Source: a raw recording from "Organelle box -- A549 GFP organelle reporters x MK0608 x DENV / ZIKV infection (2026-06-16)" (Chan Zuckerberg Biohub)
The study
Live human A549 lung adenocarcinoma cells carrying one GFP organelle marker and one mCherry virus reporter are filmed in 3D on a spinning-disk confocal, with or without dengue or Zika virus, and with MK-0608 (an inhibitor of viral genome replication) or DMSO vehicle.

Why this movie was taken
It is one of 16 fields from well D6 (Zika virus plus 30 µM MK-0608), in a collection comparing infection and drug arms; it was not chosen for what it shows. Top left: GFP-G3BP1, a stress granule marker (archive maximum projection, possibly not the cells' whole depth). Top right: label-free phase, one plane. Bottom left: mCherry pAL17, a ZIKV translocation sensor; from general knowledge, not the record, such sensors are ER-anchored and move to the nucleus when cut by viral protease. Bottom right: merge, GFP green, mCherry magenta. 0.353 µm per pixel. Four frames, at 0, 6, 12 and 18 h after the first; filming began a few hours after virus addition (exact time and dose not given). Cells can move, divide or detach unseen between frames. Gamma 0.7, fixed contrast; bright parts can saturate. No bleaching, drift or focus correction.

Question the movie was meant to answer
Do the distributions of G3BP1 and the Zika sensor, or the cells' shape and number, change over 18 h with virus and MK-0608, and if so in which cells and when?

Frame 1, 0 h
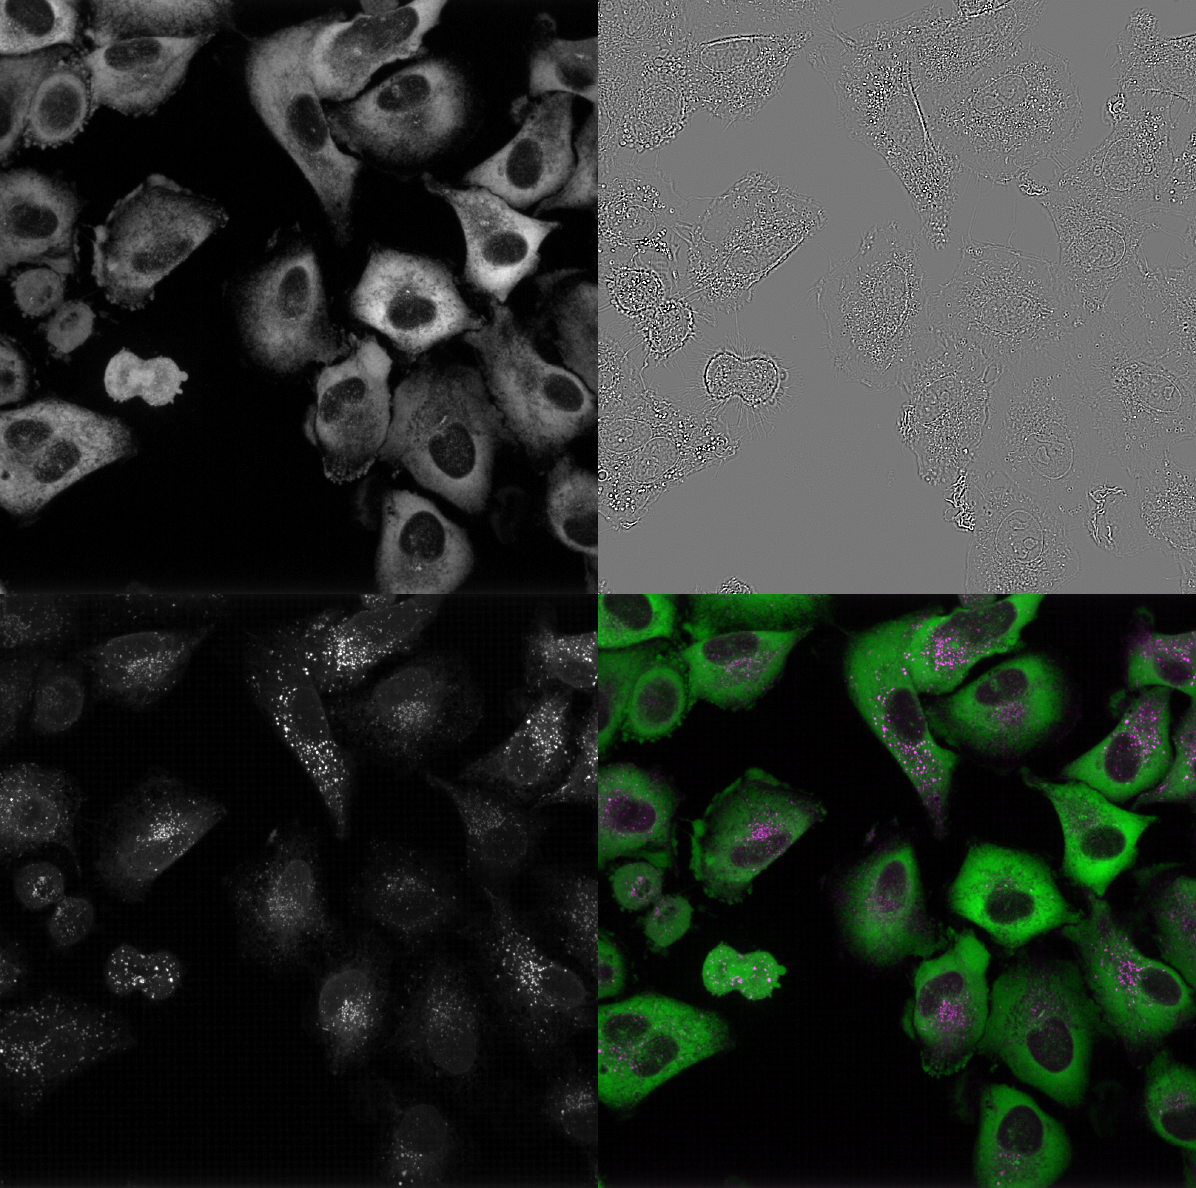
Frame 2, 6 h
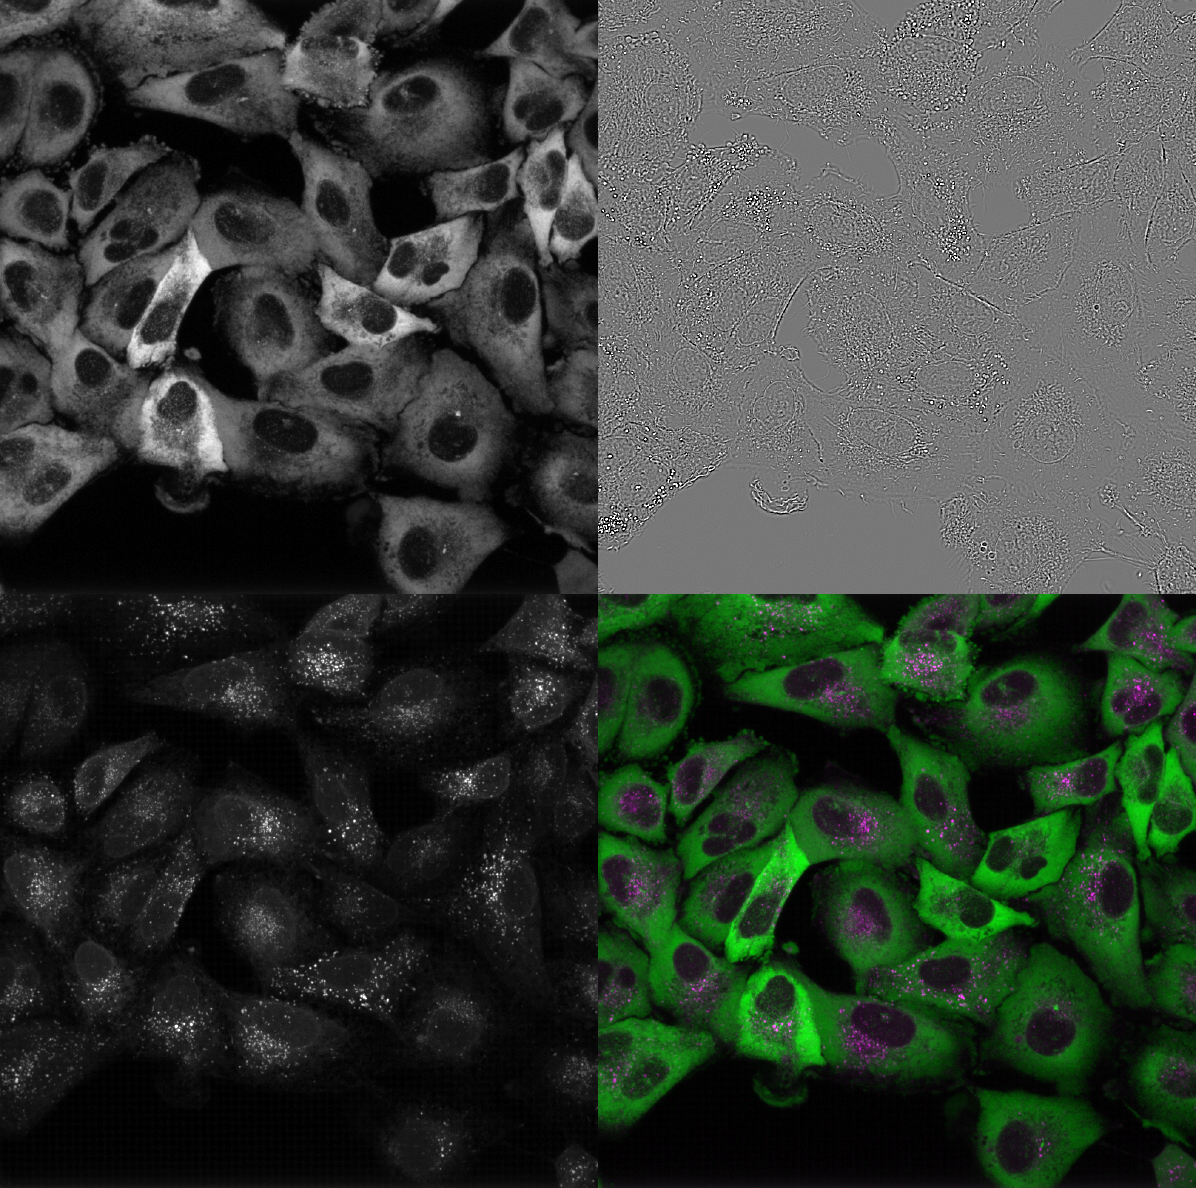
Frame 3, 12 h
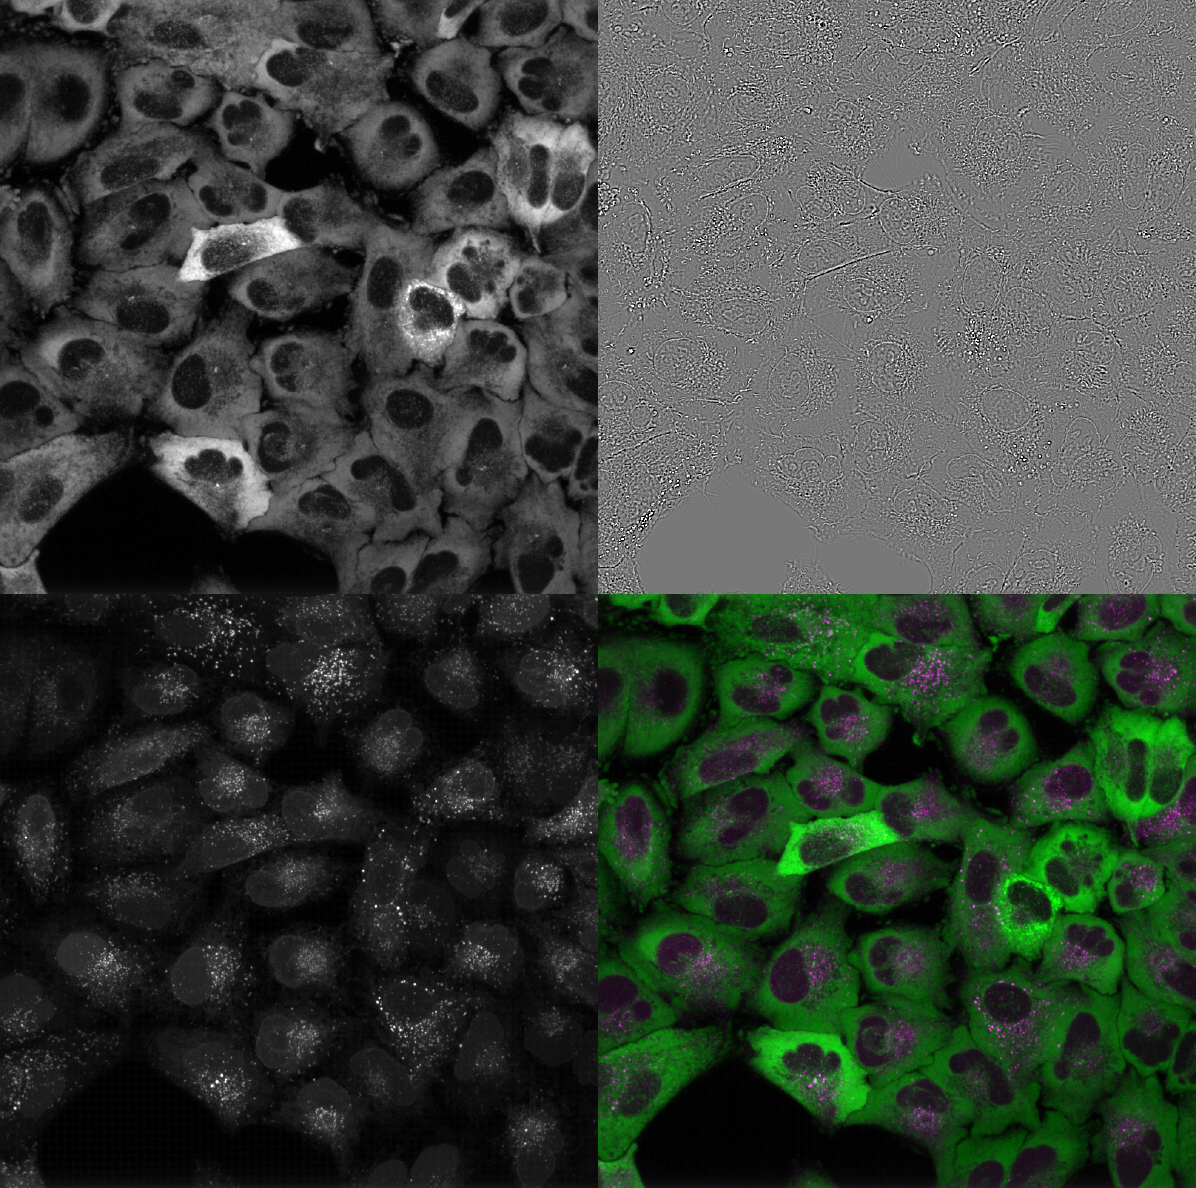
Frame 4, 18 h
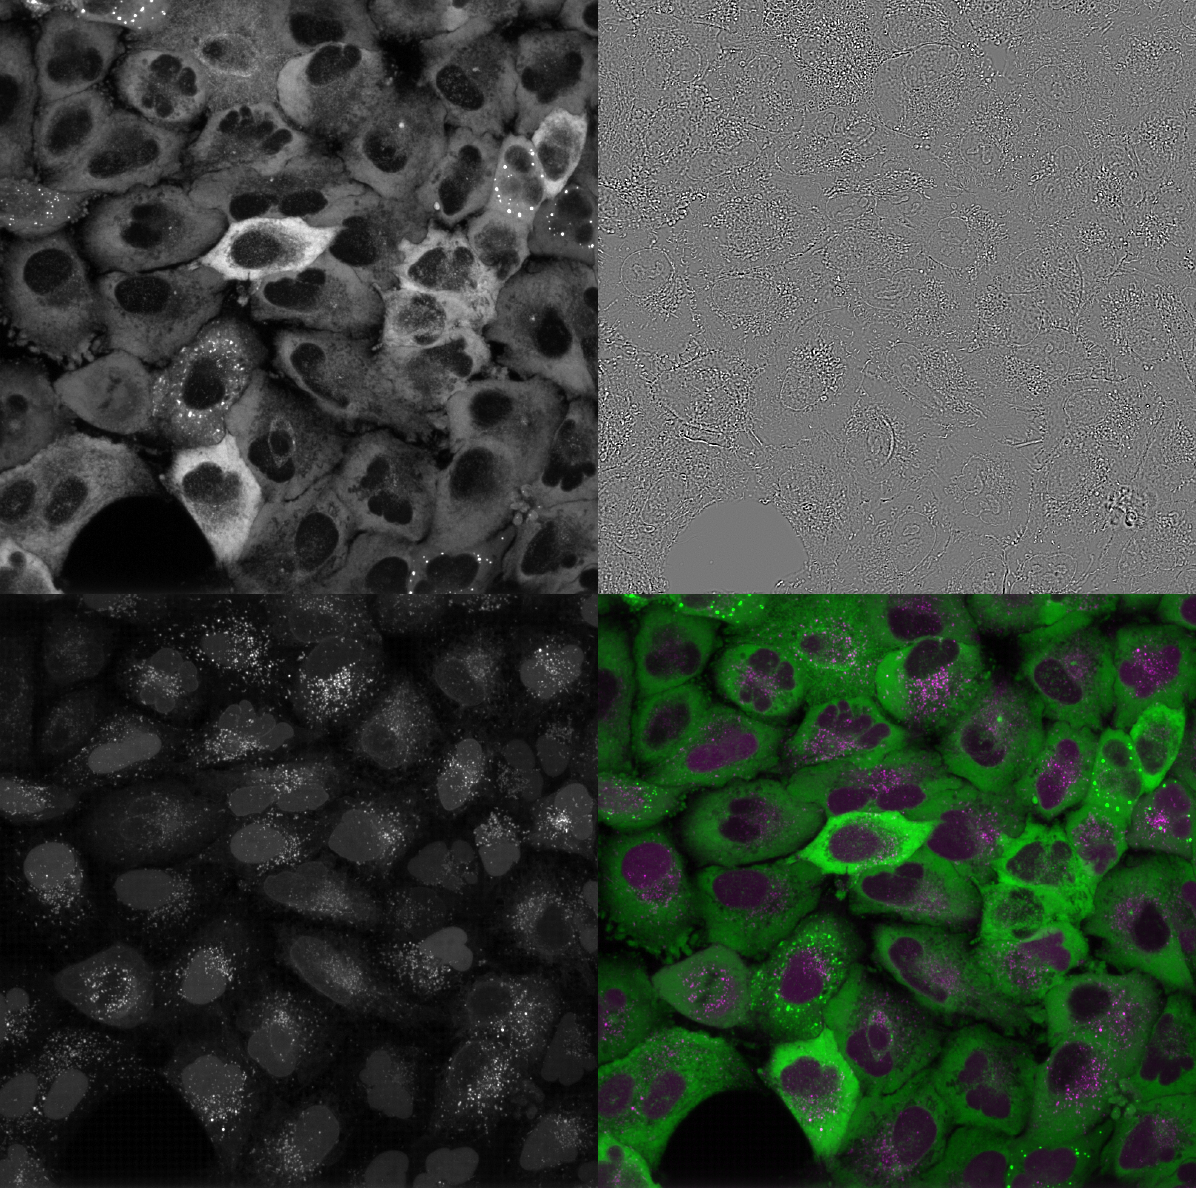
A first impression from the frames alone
Zika sensor enters a subset of nuclei despite 30 µM MK-0608. Smooth mCherry stands above the cytoplasm in about a third of measurable nuclei at 12 h and over half at 18 h. Unfilled nuclei still lie beside filled ones. A fully effective polymerase block should allow little protease to build up. Companion fields without virus lack this shift, and a vehicle-treated infected field shows it more strongly. Inference: either some genomes replicate despite the drug, or protease made from incoming genomes cuts the sensor slowly until the product accumulates. The second option would make the sensor a readout of translation more than of replication.

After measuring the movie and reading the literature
Zika's protease signal appears despite drug
In two imaged fields of one Zika-infected well given a replication-blocking drug, a reporter of the viral protease entered 22 of 34 and 9 of 32 measured nuclei by 18 hours, against none of 47, 39 and 37 in three uninfected fields, most simply because the drug slows the virus without stopping it, which was not tested directly.

What cannot be tested comes first: no viral RNA, NS3 stain, uncleavable sensor, dose series or tracked cell is available, and each condition is one well. The cause of the signal is therefore inferred.

The sensor is thought to be held at the endoplasmic reticulum until viral protease frees its mCherry to enter the nucleus (general knowledge; related sensors).

What is seen holds. In drug-treated infected field D6_15, nuclei above the uninfected 99th percentile are 0/17, 0/25, 11/37 and 22/34 at 0, 6, 12 and 18 h. In D6_2, same well, they are 4/33 at 12 h and 9/32 at 18 h. Vehicle-treated C6_0 has 23/35 and 15/21. Uninfected fields have 0/214 at 12-18 h, though 4/149 earlier. The percentages shift with segmentation: D6_15 spans 14-30% at 12 h and 42-65% at 18 h. D6_2 at 12 h is not clearly above uninfected (0-12%, p=0.052). Filled and unfilled nuclei are neighbours, but vehicle also has unfilled ones, so the mosaic is not a drug signature.

D6_15 looks like a delayed version of the one vehicle field: lower at 12 h in all three settings, nearly level at 18 h. Its starting density was lower, so the delay may not be due to the drug alone.

The first reader left two options open: residual replication or protease from incoming genomes. I favour the first, at about 72%. Filling starts late and is still rising at 18 h. Clustered G3BP1 granules also come late: 103 at 12 h and 303 at 18 h in vehicle, 60 and 30 at 18 h in the drug fields, 0-2 in uninfected frames (one unchecked hit of 6 in D6_2 at 6 h). In A549 cells Zika activates PKR after 12 h, so late granules hint at copied RNA, but that paper also names mitochondrial RNA as a possible trigger. The link inside single cells is weak: of nuclei with many loosely detected granules, 2/4, 1/4 and 5/9 were filled in D6_15, D6_2 and C6_0.

Residual replication would be unsurprising: in Vero cells the virus-yield EC50 is 9.6 µM and 22 µM lowers viral RNA by 1.7 log10, although antigen was nearly lost at 11 µM.

Projection could add overlying sensor to a nucleus but would do so in uninfected cells too. The record has no result and no paper. The nearest paper opened is PMC5850402, the same kind of sensor in the same cells; only its behaviour under MK-0608 is left as new. Strand-specific RNA FISH and a replication-dead genome would decide.

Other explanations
1. Protease made only from incoming genomes slowly cuts the sensor. FOR: 7DMA blocks polymerase, not initial translation; cleaved product can accumulate, and stable NS3 or a detection threshold would give a late signal. AGAINST: rise is late and still continuing at 18 h, and granules appear late. Filming started a few hours after infection, so the earliest phase is unseen. Not excluded; about 15%.
2. Drug added after some genomes had replicated. Drug timing is not in the record; 7DMA could be added until about 10 h pi in Vero. A variant of incomplete block, inside the 72%.
3. Virus-independent filling (drug, mitosis, crowding, leak): 0/214 uninfected nuclei at 12-18 h in the first setting, though 4/149 at 0-6 h and at least 2 at 12-18 h in the third. About 2%.
4. Nuclear barrier loss instead of sensor cleavage: G3BP1 stays excluded from filled nuclei; no uncleavable sensor. About 3%.
5. Imaging or projection artefact: about 1%. In a maximum projection, sensor above or below a nucleus can add to its signal; the record says GFP is a maximum projection and does not say so for mCherry. This would affect uninfected fields too and would not give smooth sharply bounded nuclei. Fixed contrast; gamma and 8-bit scaling distort amounts, not the presence.
6. Field or well differences (density, infected dose, sensor level). One well per condition, so the size of the delay, and even a drug effect as such, is not established. About 7%, with other unlisted causes.
Mosaicism does not discriminate: unfilled nuclei may be uninfected, infected late, or low in sensor; C6_0 has them too. Filling does not track G3BP1 level in D6_15 (rho -0.09, p 0.6).

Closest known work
Nearest: PMC5850402 (opened): ZIKV-NLS-GFP sensor in A549; nuclear translocation by about 10 h, cleavage from 8 h, fraction of nuclear cells rising over 28 h at MOI 10; mock included. Same cell type, virus and sensor logic; no MK-0608 arm in the passages read. What is left as new is only the sensor seen under MK-0608, in one well.
PMC4862633 (opened): 7DMA (= MK-0608) against ZIKV in Vero: EC50s, 1.7 log10 RNA reduction at 22 µM, near-complete antigen loss at 11 µM, addition can wait until about 10 h pi. Same drug and virus; no protease sensor, other cells.
PMC9640912 (opened): FlavER, ER-anchored NLS reporter, DENV in U2OS; onset about 8 h, half maximum about 14 h; mock and inactive protease negative. No replication inhibitor arm in the passages read.
PMC10653888 (opened): PKR-dependent eIF2α phosphorylation after 12 h in ZIKV-infected A549; no sensor or MK-0608 in the passages read.
PMC6613768 (abstract only): flaviviruses limit stress granules and ZIKV disrupts arsenite-induced ones, unlike the late granules seen here.
PMC7229856 (abstract only): NS5 inhibits translation of the viral genome; background to the translation option.

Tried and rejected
First segmentation included cell gaps and single lobes; refined in checks. A check printed nothing and is not used. Loose granule detection did not separate drug from control fields; the strict clustered measure finds the obvious C6_0 granules, with 0-2 in uninfected frames and one unchecked 6 h hit (6 granules) in D6_2. An earlier draft of this report said most granule cells had filled nuclei and that the 12 h order held for both drug fields in all settings; my own numbers do not support either, and both are withdrawn. Cells were not tracked across 6 h gaps. Ratio against cytoplasmic mCherry is negatively correlated in infected fields but built into the ratio. By-eye inspection of lobed nuclei was not made into a count.

